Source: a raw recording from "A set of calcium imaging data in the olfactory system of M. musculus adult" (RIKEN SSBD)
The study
In vivo two-photon GCaMP imaging of the adult mouse olfactory system (sensory neurons, their axon terminals, and mitral/tufted cells), comparing activity during nasal airflow and during odors at several dilutions.

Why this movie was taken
It is one of many trials, collected to compare odors under continuous and periodic airflow; nobody chose it for what it shows. It films mitral/tufted cells in the olfactory bulb (dendrites in glomeruli, inferred). GCaMP (variant not recorded) brightens when calcium rises. Odor valeraldehyde 1:100 and continuous airflow instead of sniff pulses are inferred from file labels; the odor itself may be pulsed. Both panels show the same 509 x 24 µm strip, 0.66 µm per displayed pixel. Top: gray fluorescence, fixed contrast, lightly smoothed. Bottom: dF/F against the mean of 47-52 s, blurred 4 µm: black no change, red +30%, yellow +80%, white +150% or more, blue -25%, cyan -50%. The 207 frames, 0.106 s apart, each average 3 scans and cover 47.0-68.8 s of a 76 s recording. Stimulus times are not recorded; onset near 54 s is inferred from other trials in the series, and offset is unknown. No motion or bleaching correction, so drift or focus shifts can mimic changes.

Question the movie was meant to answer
Does fluorescence in the strip change around the inferred odor time under continuous airflow, and if so where, in which direction and with what time course?

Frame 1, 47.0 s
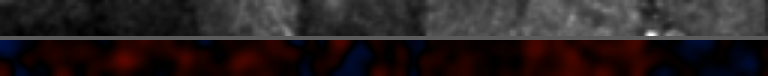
Mitral and tufted cells, the output neurons of the olfactory bulb, carry the calcium signal here. Each normally sends an apical dendrite into one glomerulus, where axons of sensory neurons expressing the same odorant receptor release glutamate onto it. Periglomerular and short-axon cells shape that input, and granule cells inhibit the output cells through their lateral dendrites. GCaMP reports the calcium that enters with synaptic drive and spikes, so excitation should raise fluorescence, while suppression may lower it if resting activity is high enough. Valeraldehyde should drive only glomeruli whose receptors bind it. Continuous airflow removes the sniff-locked pulses that normally pace input, so the trial can ask whether responses persist, adapt or turn into inhibition.

The strip crosses brighter, finely textured territories separated by darker stretches. These are probably dendritic tufts of different glomeruli, though uneven labelling or depth could also divide the tissue this way. A few compact, very bright spots may be processes or somata with high resting signal.

The network appears to be near rest, about 7 s before the inferred odor onset. Calcium departs only weakly from baseline, slightly up across several territories and slightly down in small patches. Spontaneous activity, noise or slight tissue movement could each produce this, and one frame cannot separate them.

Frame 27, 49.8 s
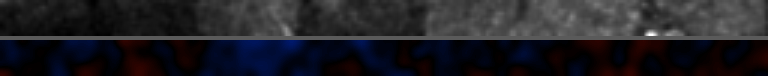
Before the inferred odor onset, the output neurons show only weak, unsettled calcium activity, but it fluctuates in territory-sized units. The largest event is in the broad tuft nearest the compact bright spots, which rises nearly 10% at 48.2 s and again about 7% at 48.6 s, then settles slightly below baseline by 49.2 s. The finely textured tuft crossed by a slanting process is mostly about 5% above baseline until 49.0 s, falls below it by 49.3 s and remains there at 49.8 s. Each change largely stops at the territory's own borders, which supports the idea that these are single glomeruli and makes pure pixel noise less likely. Mitral and tufted cells of one glomerulus share receptor input and are coupled, so spontaneous drive that waxes and wanes could move their dendrites together. Lateral structure holds its place, but a small focus shift could still contribute.

The dips are not evidence of odor inhibition: they are small, and the baseline average includes these same seconds. The slight rise across several territories at 47.0 s did not last as a common change, so it was probably background fluctuation.

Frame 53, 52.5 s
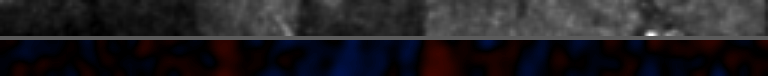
The bulb's output neurons still show no sustained response, as expected before the inferred odor onset near 54 s. The interval's largest change is a brief rise of about 11% at 50.0 s in the darker tuft on the far side of the slanting process, gone within about 0.3 s. It fills that tuft and stops at its borders while neighbours stay near baseline, so a spontaneous burst of shared glomerular input fits better than a focus shift.

The tuft crossed by the slanting process moves repeatedly between slightly below and slightly above baseline: about 5% low at 50.7 s, about 5% up at 51.0 s, about 9% low at 51.4-51.6 s, level at 51.8 s, low again at 52.1 s and near baseline by 52.5 s. The dip noted earlier was therefore part of this flicker, not the start of a lasting suppression.

Some fluctuations are shared. The darker tuft partly joins the rise at 51.0-51.1 s, while the broad tufts dip; at 51.6 s most of these regions dip together, sparing the dimmest stretch. Common spontaneous input, local inhibition or breathing- and pulse-related focus shifts could each produce such quick, small reversals.

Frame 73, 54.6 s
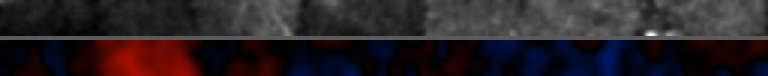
One group of mitral/tufted dendrites has begun to take up calcium, probably as valeraldehyde arrives. The dim territory beside the one crossed by the slanting process is at baseline until 54.5 s, then about 15% above it by 54.6 s. The rise fills a stretch about 60 µm wide, a plausible width for one glomerulus, and stops sharply where the brighter tuft begins. Sensory axons carrying a matching receptor are probably releasing glutamate onto these dendrites, whose synaptic drive and spikes admit calcium together.

The timing fits the inferred onset near 54 s, and this territory had stayed within about 5% of baseline until now. Neighbours stay near baseline or slightly below, so a shared focus shift explains it poorly, though a spontaneous burst remains possible until the signal persists. The territory's low resting fluorescence also makes a modest absolute gain a large fractional one.

Other tufts keep their earlier flicker. The slanting-process tuft stays about 4-8% low for most of 52.8-54.2 s before returning to baseline, and the broad tuft nearest the bright spots dips about 8% at 53.8 s; both come before this rise and are not odor-evoked inhibition.

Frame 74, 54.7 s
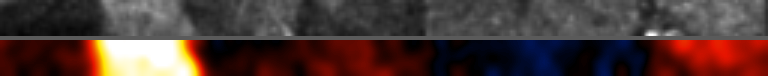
The mitral/tufted dendrites that began responding at 54.6 s now take up calcium together in a steep surge: within about 0.1 s their fluorescence goes from roughly 15% above baseline to about 150%, and the once-dim territory stands out in the raw signal. The surge fills the same stretch and ends sharply at both borders, strengthening the case for a single glomerulus. Strong receptor input, probably amplified by excitation among its sister cells, could recruit them this synchronously. A focus shift now explains it poorly, although one frame still cannot show persistence.

A second tuft territory, beyond the compact bright spots, rises about 20% from near baseline in this same frame. It may receive weaker odor drive, perhaps through lower receptor affinity, but it needs to last to count as a sustained response. The dimmest stretch and the darker tuft beyond the slanting process are up only 5-10%, at the edge of earlier flicker. The broad tufts remain near or slightly below baseline, so lateral inhibition is not yet evident.

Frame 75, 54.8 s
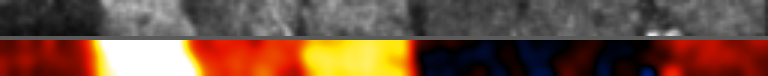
Valeraldehyde drive is probably recruiting more glomeruli, each on its own schedule. The first-responding dendrites stay at or above 150%, so their surge has lasted into a second frame. The darker tuft on the far side of the slanting-process territory now jumps from about 10% to roughly 90% above baseline within 0.1 s. Its calcium rise fills about 65-70 µm and stops sharply at the dark gap beyond, suggesting a second glomerulus with matching receptors. The delay of about one frame could reflect lower receptor affinity as odor builds up, or slower local recruitment.

The slanting-process territory between them rises to about 35%, more evenly than scattered light from its neighbours would predict. It also stayed near baseline when the first neighbour was already bright, so a weaker response of its own is likely. The dimmest stretch, on the other side of the first responder, is also up evenly by about 15%, the likely start of a weak response there.

The broad tufts beyond the gap remain near baseline, so recruitment is selective. The tuft past the bright spots is up about 17%, slightly weaker, so its response remains tentative.

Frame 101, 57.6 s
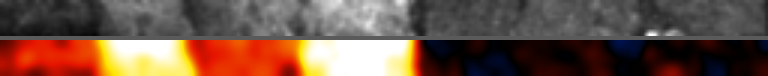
Valeraldehyde drive is now sustained but arrives in pulses. Calcium in all four responders peaks near 54.9-55.0, 55.6, 56.2, 56.8 and 57.4 s and falls between peaks, a spacing of 0.60 s with almost no jitter. Such regularity from the very first rise points to a clock outside the animal, most likely pulsed odor delivery. Other continuous-airflow trials of this series show the same 0.6 s pulses during odor and no such rhythm before it, and 0.6 s is also the artificial sniff interval of the periodic trials. Free breathing or a bulb rhythm is therefore unlikely to set the pace.

The tufts change differently from pulse to pulse. The two strong tufts return to at least 150% each time and drop to about 90-115% between. The slanting-process tuft weakens, its peaks falling from about 65-70% to 50% and its troughs from about 27% to 15%, as receptor adaptation or growing inhibition would produce. The dimmest stretch strengthens instead, peaking near 20, 35, 45, 50 and 55%. It grows while its neighbour's peaks stay level, so scattered light explains it poorly; repeated pulses probably facilitate or build up its weak input.

The broad tufts stay near baseline, arguing against a global focus shift. The tuft past the bright spots returned to baseline by about 55.2 s, so it gave only a brief onset response.

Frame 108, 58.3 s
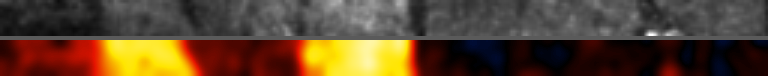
The four responding groups of mitral/tufted dendrites keep following the pulsed valeraldehyde drive together, on top of their sustained response. The first- and second-responding tufts are down to roughly 95-110% above baseline by 57.7-57.8 s, are back at 150% by 58.0 s, then decline again to about 85-95% by 58.3 s. The slanting-process and dimmest tufts follow the same course at smaller size, reaching about 50% before dropping to 10-15%. Each therefore keeps its own response strength but shares the timing.

The climb takes about 0.2-0.3 s and the decline about 0.3 s, as if a brief volley of input were followed by calcium clearance and indicator decay. The peak at 58.0 s follows the one at 57.4 s by 0.6 s, the same interval as in every cycle since onset, so pulsed odor delivery remains the simplest pacemaker. A pressure change accompanying each odor pulse could add to it: in periodic-airflow trials of this series the slanting-process tuft also follows odor-free artificial sniffs.

The broad tufts show only weak, patchy dips. Focus shifts could add slightly to the pulsing, but inhibition is not evident in them.

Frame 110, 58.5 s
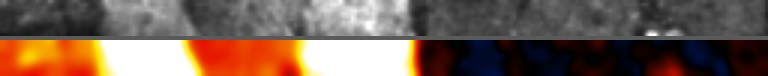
The responding mitral/tufted dendrites receive another shared volley of valeraldehyde-driven input, on course to peak 0.6 s after the last one at 58.0 s. The interval has not varied since onset, which fits pulsed odor delivery better than breathing, although a slight pressure pulse with each delivery could contribute.

The volley does not reach every tuft equally fast. The first responder climbs from roughly 85% to about 145% above baseline by 58.4 s, while the second is at about 127% and passes 150% only by 58.5 s. The slanting-process tuft makes its larger step late, going from 20% to about 40%, and the dimmest from 30% to about 50%. The lead of the first responder repeats its order at onset, perhaps reflecting higher receptor sensitivity or faster local recruitment.

Adaptation differs among tufts. In the raw signal the strong tufts still come close to their earlier peaks, whereas the slanting-process tuft has lost strength since the first two pulses, when it reached 65-70%. The broad tufts remain within their patchy flicker.

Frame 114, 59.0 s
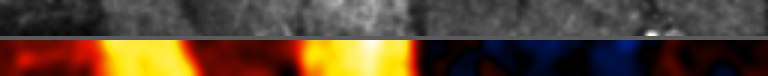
Synaptic drive to the responding mitral/tufted dendrites falls away between volleys, and their calcium drains by different amounts. The volley peaks at about 58.6 s, when the slanting-process tuft reaches about 47% above baseline. The first responder and the dimmest tuft top out slightly earlier and lead the decay, repeating their lead at onset. The steepest shared drop follows at 58.9 s, when input has probably largely paused and clearance and indicator decay dominate.

By 59.0 s the two strong tufts still hold roughly 90-95%, more in the core of the second, whereas the slanting-process tuft is down to about 10%. That near-return to baseline between two bright neighbours further argues that scattered light adds little to its signal. Its weak input may drive spikes mainly around volley peaks, while the strong tufts carry calcium over between volleys.

This trough comes 0.6 s after the one at 58.3 s, so the drive is keeping its regular interval. The broad tufts dip weakly and in shifting patches, still not clear inhibition.

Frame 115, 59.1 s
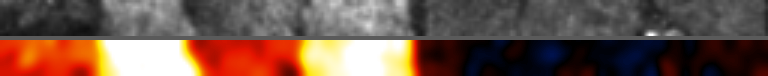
The next volley of valeraldehyde-driven input reaches all four responding groups of mitral/tufted dendrites. Within about 0.1 s the first responder climbs from roughly 90% to 150% above baseline, while the second starts slightly higher but reaches the display ceiling only in its core. The first responder's faster gain matches its earlier lead, fitting stronger or faster recruitment.

The slanting-process tuft rises from about 10% to 27% and the dimmest from about 15% to 35-40%. The slanting-process tuft moves with the second responder rather than the first, as in earlier pulses; the lag behind the first is shorter than one frame, so it shows as a smaller step rather than a missed frame.

The rise begins 0.6 s after the previous one began, so the pulses keep strict time. Breathing that varies from cycle to cycle would not do this, and pulsed odor delivery remains the likeliest pacemaker. The broad tufts mostly keep their patchy flicker, arguing against a whole-field focus shift.

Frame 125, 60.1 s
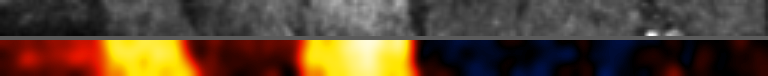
The responding mitral/tufted dendrites complete one volley, receive another, and are draining again by 60.1 s. Calcium tops out near 59.2 s, falls to a trough at 59.5-59.6 s, returns to its peak by 59.8 s and drops steeply after 59.9 s. Peaks and troughs both recur 0.6 s apart, as they have since onset, so the drive is strictly periodic and most likely set by pulsed odor delivery.

Each tuft keeps its own strength. The slanting-process tuft swings from about 43% above baseline to 13%, back to 43%, then to 8%, while the two strong tufts retain roughly 85-105% at the troughs. Adaptation differs too: the slanting-process tuft has lost over a third of its early peak of 65-70%, whereas the raw signal of the strong tufts has declined by only about 10%. The dimmest tuft holds at about 50%, well above its first two pulses.

The broad tuft nearest the bright spots is faintly higher near peaks and lower at troughs, suggesting shared weak input or some movement. One small patch near the dark gap stays slightly low until 59.9 s, too weak to call inhibition.

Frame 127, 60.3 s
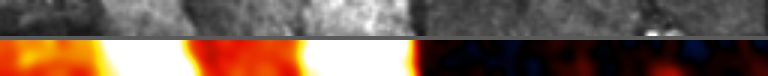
The responding mitral/tufted dendrites receive another volley, rising again about 0.6 s after the previous rise, in step with every pulse since onset. Calcium enters in two steps. By 60.2 s the first responder has climbed from about 85% to 130% above baseline, overtaking the second, which goes from about 100% to 125% and gains less outside its core. By 60.3 s both are at or beyond 150%. The first responder's lead thus recurs, fitting more sensitive receptors or faster local recruitment.

The slanting-process tuft rises only from about 8% to 16% before jumping to 33%, and the dimmest goes from about 17% to 50%. Weak input may recruit spikes mainly late in the rise, although slow indicator kinetics could also shape this.

The broad tufts move from faintly low to near baseline, again following the cycle weakly; movement or faint shared input could explain this. Whether 60.3 s is the peak is not yet known.

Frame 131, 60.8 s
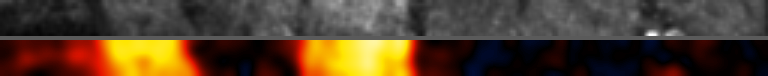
The responding mitral/tufted dendrites finish this volley and drain further than in recent cycles. Calcium peaks around 60.3-60.4 s, with the slanting-process tuft topping out at about 45% above baseline at 60.4 s while the dimmest is already easing. The first responder begins to fade by 60.5 s, before the second, so its lead again appears in the decay. The steepest shared fall follows at 60.7 s, probably as sensory input pauses and clearance and indicator decay take over.

By 60.8 s the slanting-process tuft is back near baseline for the first time since it was recruited, so its response is now almost wholly phasic. The first responder holds only about 75-85%, and the second roughly 80-110%, strongest in its core. This deeper trough could mean a longer pause, weakening odor drive or building inhibition; the next volley should help separate these.

The broad tufts stay within their faint flicker. A small patch by the compact bright spots rises and falls with the volley, but slight movement of those bright edges could explain it.

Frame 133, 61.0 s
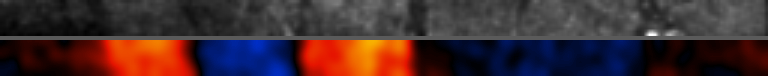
Drive to all four responding groups of mitral/tufted dendrites is collapsing, and the slanting-process tuft now goes below rest. About 0.6 s after the last peak the next pulse should be cresting, yet no rise has begun. The two strong tufts keep draining, to about 40% above baseline, their lowest since recruitment, and the dimmest nears baseline. Because every earlier pulse kept its 0.6 s interval, this first missed one probably means that odor delivery has ended.

The slanting-process tuft falls from near baseline to about 7% below by 60.9 s and 13-15% below by 61.0 s, up to both borders and visibly darker in the raw signal. This exceeds its earlier flicker. Its resting activity could be silenced by withdrawal of tonic sensory input after adaptation, or by granule or periglomerular inhibition built up during the response; its shrinking peaks and deepening troughs suggest that either process began during the odor.

The broad tuft nearest the bright spots also dips by about 5%. Tissue beyond the spots does not, so a uniform focus shift fits poorly, but suppression must persist to be convincing.

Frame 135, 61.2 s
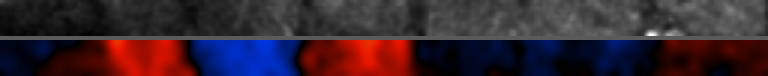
Valeraldehyde drive has probably ended: about 0.8 s after the last peak, a pulse that had recurred every 0.6 s has failed to appear. Without new input, calcium in the first responder drains from about 40% to 20% above baseline. The second falls from about 40% to roughly 25% in its core and 10% along the edge facing the slanting-process tuft. Dendrites there may clear calcium sooner or share that neighbour's suppression. The dimmest tuft now straddles baseline.

The slanting-process tuft sinks further, to about 17-18% below rest, with its decline slowing and its borders still sharp. Its bright resting signal suggests tonic activity, and in periodic-airflow trials of this series it follows odor-free airflow, so part of that tone is probably sensory. Adapted sensory axons, or granule and periglomerular inhibition, could remove it. Imaging of glutamate onto these dendrites elsewhere found that suppressed calcium usually came with reduced glutamate input (PMC8059884), which favours lost excitation without excluding inhibition.

The broad tufts stay only faintly low and do not deepen with it, so the suppression is local and poorly explained by focus shift or bleaching. The tuft beyond the bright spots, quiet since its onset response, steps up to about 5% above baseline just as the pulse fails.

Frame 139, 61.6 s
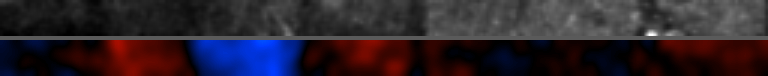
The output neurons are now in a post-odor state: excitation fades while suppression holds. No pulse has come for about 1.2 s since the last peak, twice the fixed interval, so valeraldehyde drive has very probably stopped. Calcium in the first responder drains from about 22% to 11% above baseline, and the second from about 19% to 7%, as expected from clearance and indicator decay. The dimmest tuft is near rest.

The slanting-process tuft has nearly stopped sinking, at about 18-20% below baseline and slightly deeper on the side facing the second responder. Its resting firing may be nearly silenced, leaving calcium close to a floor, or inhibition may be balancing the remaining drive. The broad tufts drift back to near baseline meanwhile, which further separates this suppression from focus shift.

The tuft beyond the bright spots holds its step of about 5% above baseline. Release from inhibition exerted during the odor could raise it, and the abrupt start argues against slow drift. The second responder's edge beside the slanting-process tuft settles near rest without going below, so earlier clearance now seems likelier there than shared suppression.

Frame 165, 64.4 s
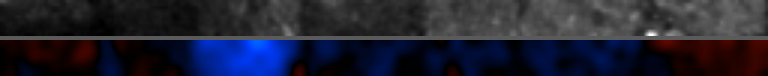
The bulb's output neurons have largely cleared their odor-evoked calcium, but the slanting-process tuft remains suppressed. No further pulse appears, supporting the end of valeraldehyde drive. The first and second responders fade mostly by 62.3-62.6 s and then stay near rest, as does the dimmest tuft.

The slanting-process tuft deepens slightly more, from about 19% to 24% below baseline by 61.9 s, holds there until 63.5 s and eases to about 21% by 64.4 s, deepest in its core toward the second responder. This suppression has lasted over 3 s and outlives its neighbours' calcium tails, so slow indicator kinetics cannot explain it. Adapted sensory input, sustained granule or periglomerular inhibition, or afterhyperpolarization could keep firing low. The strong responders show no comparable undershoot, perhaps because their dim resting signal reflects little activity to silence.

The broad tufts lie only about 2-4% below baseline, within earlier flicker or slow drift. The tuft beyond the bright spots stays about 5% above, as it has since the odor pulses stopped. Its abrupt start suggests disinhibition or an offset response rather than drift, and another continuous-airflow valeraldehyde trial shows the same step.

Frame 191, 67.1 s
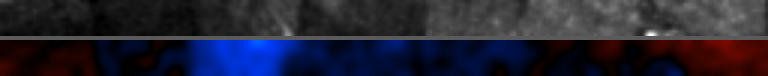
Inhibition, or loss of tonic drive, still holds the slanting-process tuft at a low calcium level, about 6 s after it first sank and roughly as long as the excitation lasted. Its calcium eases to about 15% below baseline at 65.3 s and then stays near 18%, touching 20% by 67.1 s, so it has recovered only slightly from its low of about 24%. The margin along the slanting process, beside the second responder, lies only about 10% below baseline; local recovery or slight movement of that process could explain it. So long a hold makes a simple afterhyperpolarization less likely, and continued granule or periglomerular inhibition or withdrawn tonic sensory input more likely.

The second responder's dendrites sit about 4-5% below rest, perhaps a weak form of the same suppression or slow drift. The broad tufts show no lasting change: they rise slightly at 64.8-65.3 s, dip, and partly return. The tuft beyond the bright spots stays 4-10% above, prolonging the shift that began when the odor pulses stopped.

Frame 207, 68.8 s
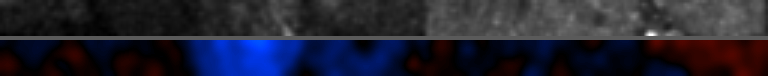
The slanting-process tuft is still suppressed when the movie ends, nearly 8 s after its calcium first sank and now longer than the odor-driven excitation lasted. It eases to about 15% below baseline around 68.0 s but is back at 18-20% from 68.3 s, so only the slight early easing from about 24% has lasted. Its edge along the slanting process stays less suppressed, about 10-12% below, where partial sampling of that process or slight movement could contribute. Lasting granule or periglomerular inhibition, or lost tonic sensory input, could keep firing low; calcium alone cannot separate them.

The first responder and the dimmest tuft stay near rest, and the second responder about 5% below, perhaps weakly suppressed. The broad tufts fluctuate without a clear lasting change, while the tuft beyond the bright spots stays about 5% above baseline, holding the shift it made at the end of the pulses. Under continuous airflow, this trial thus shows selective excitation in four tufts paced at a fixed 0.6 s, most likely by the odor pulses, then prolonged suppression in one of them. A fifth tuft answers only briefly at onset and shifts slightly upward afterwards.

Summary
Mitral/tufted dendrites normally collect glutamate from sensory axons within one glomerulus, while periglomerular and granule cells inhibit them; GCaMP reports the resulting calcium. Until about 54.5 s the strip shows only weak flicker. At 54.6 s one dim territory begins to respond, probably to valeraldehyde, and it surges to about 150% above baseline by 54.7 s. A second strong territory, the slanting-process tuft between them and, more weakly, the dimmest stretch follow at 54.8 s. The tuft beyond the bright spots rises about 20% at onset but is back at baseline by 55.2 s. The broad tufts show no lasting response.

The four responders stay active for about 6 s and pulse together ten times at a fixed 0.60 s interval. The strong tufts weaken by only about 10% in the raw signal, the slanting-process tuft falls from peaks of 65-70% to 40%, and the dimmest grows from about 20% to 50%. After a last peak at 60.4 s the next pulse fails. The strong tufts drain to near rest by about 62.5 s, while the slanting-process tuft falls below rest from 60.9 s, reaches about 24% low by 61.9 s and is still 18-20% low at 68.8 s. The tuft beyond the bright spots steps up about 5% at 61.0-61.1 s and stays there.

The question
Yes. Fluorescence changes at the inferred odor time under continuous airflow, selectively and in both directions. Four adjoining territories brighten from 54.6 s, two strongly and two weakly (54.8 and 59.1 s), and pulse until 60.4 s. One then reverses to lasting suppression (61.0 and 68.8 s). The broad tufts show only small, inconsistent changes, which argues against a whole-field focus shift.

The movie answers where, direction and time course clearly, but attribution to valeraldehyde only partly, because stimulus times are unrecorded and there is no blank. Comparison trials help: a second continuous-airflow valeraldehyde trial repeats the same pattern, including the suppression, while benzaldehyde drives a different set, with a broad tuft strong and the two strong valeraldehyde tufts much weaker. Glomerular identity is inferred.

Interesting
1. The responders pulse every 0.60 s although airflow was labelled continuous. I am confident of the clock: it hardly varies, is absent before odor, and recurs in other continuous-airflow trials. Pulsed odor delivery is the likeliest cause, with small pressure changes an alternative. Record valve times, flow and odor concentration, and compare a steady odor and blank pulses.

2. The slanting-process tuft switches from weakening excitation to suppression lasting nearly 8 s. It repeats in the second continuous valeraldehyde trial and is weaker and mostly shorter after benzaldehyde, so bleaching or focus explains it poorly. In periodic trials this tuft follows odor-free airflow, so it may lose tonic, airflow-driven input; glutamate imaging elsewhere usually found reduced input behind such suppression (PMC8059884). Inhibition by granule or periglomerular cells remains possible. Image glutamate and calcium together, and block GABA receptors locally.

3. The first responder leads the second by about 0.15 s at onset and 0.05 s in later pulses, and similarly in the other valeraldehyde trials. The lead is reliable; its cause, higher receptor sensitivity or faster local recruitment, is a guess. Image sensory axon terminals in the same glomeruli with faster scans across dilutions: a lead already present there would point to receptors.

4. The tuft beyond the bright spots answers only at onset, then shifts upward when odor stops. The step repeats in the second continuous valeraldehyde trial, and in periodic trials its airflow response shrinks during odor, so release from odor-driven inhibition is plausible. The effect is small, about 5%, and needs repeats with motion correction.

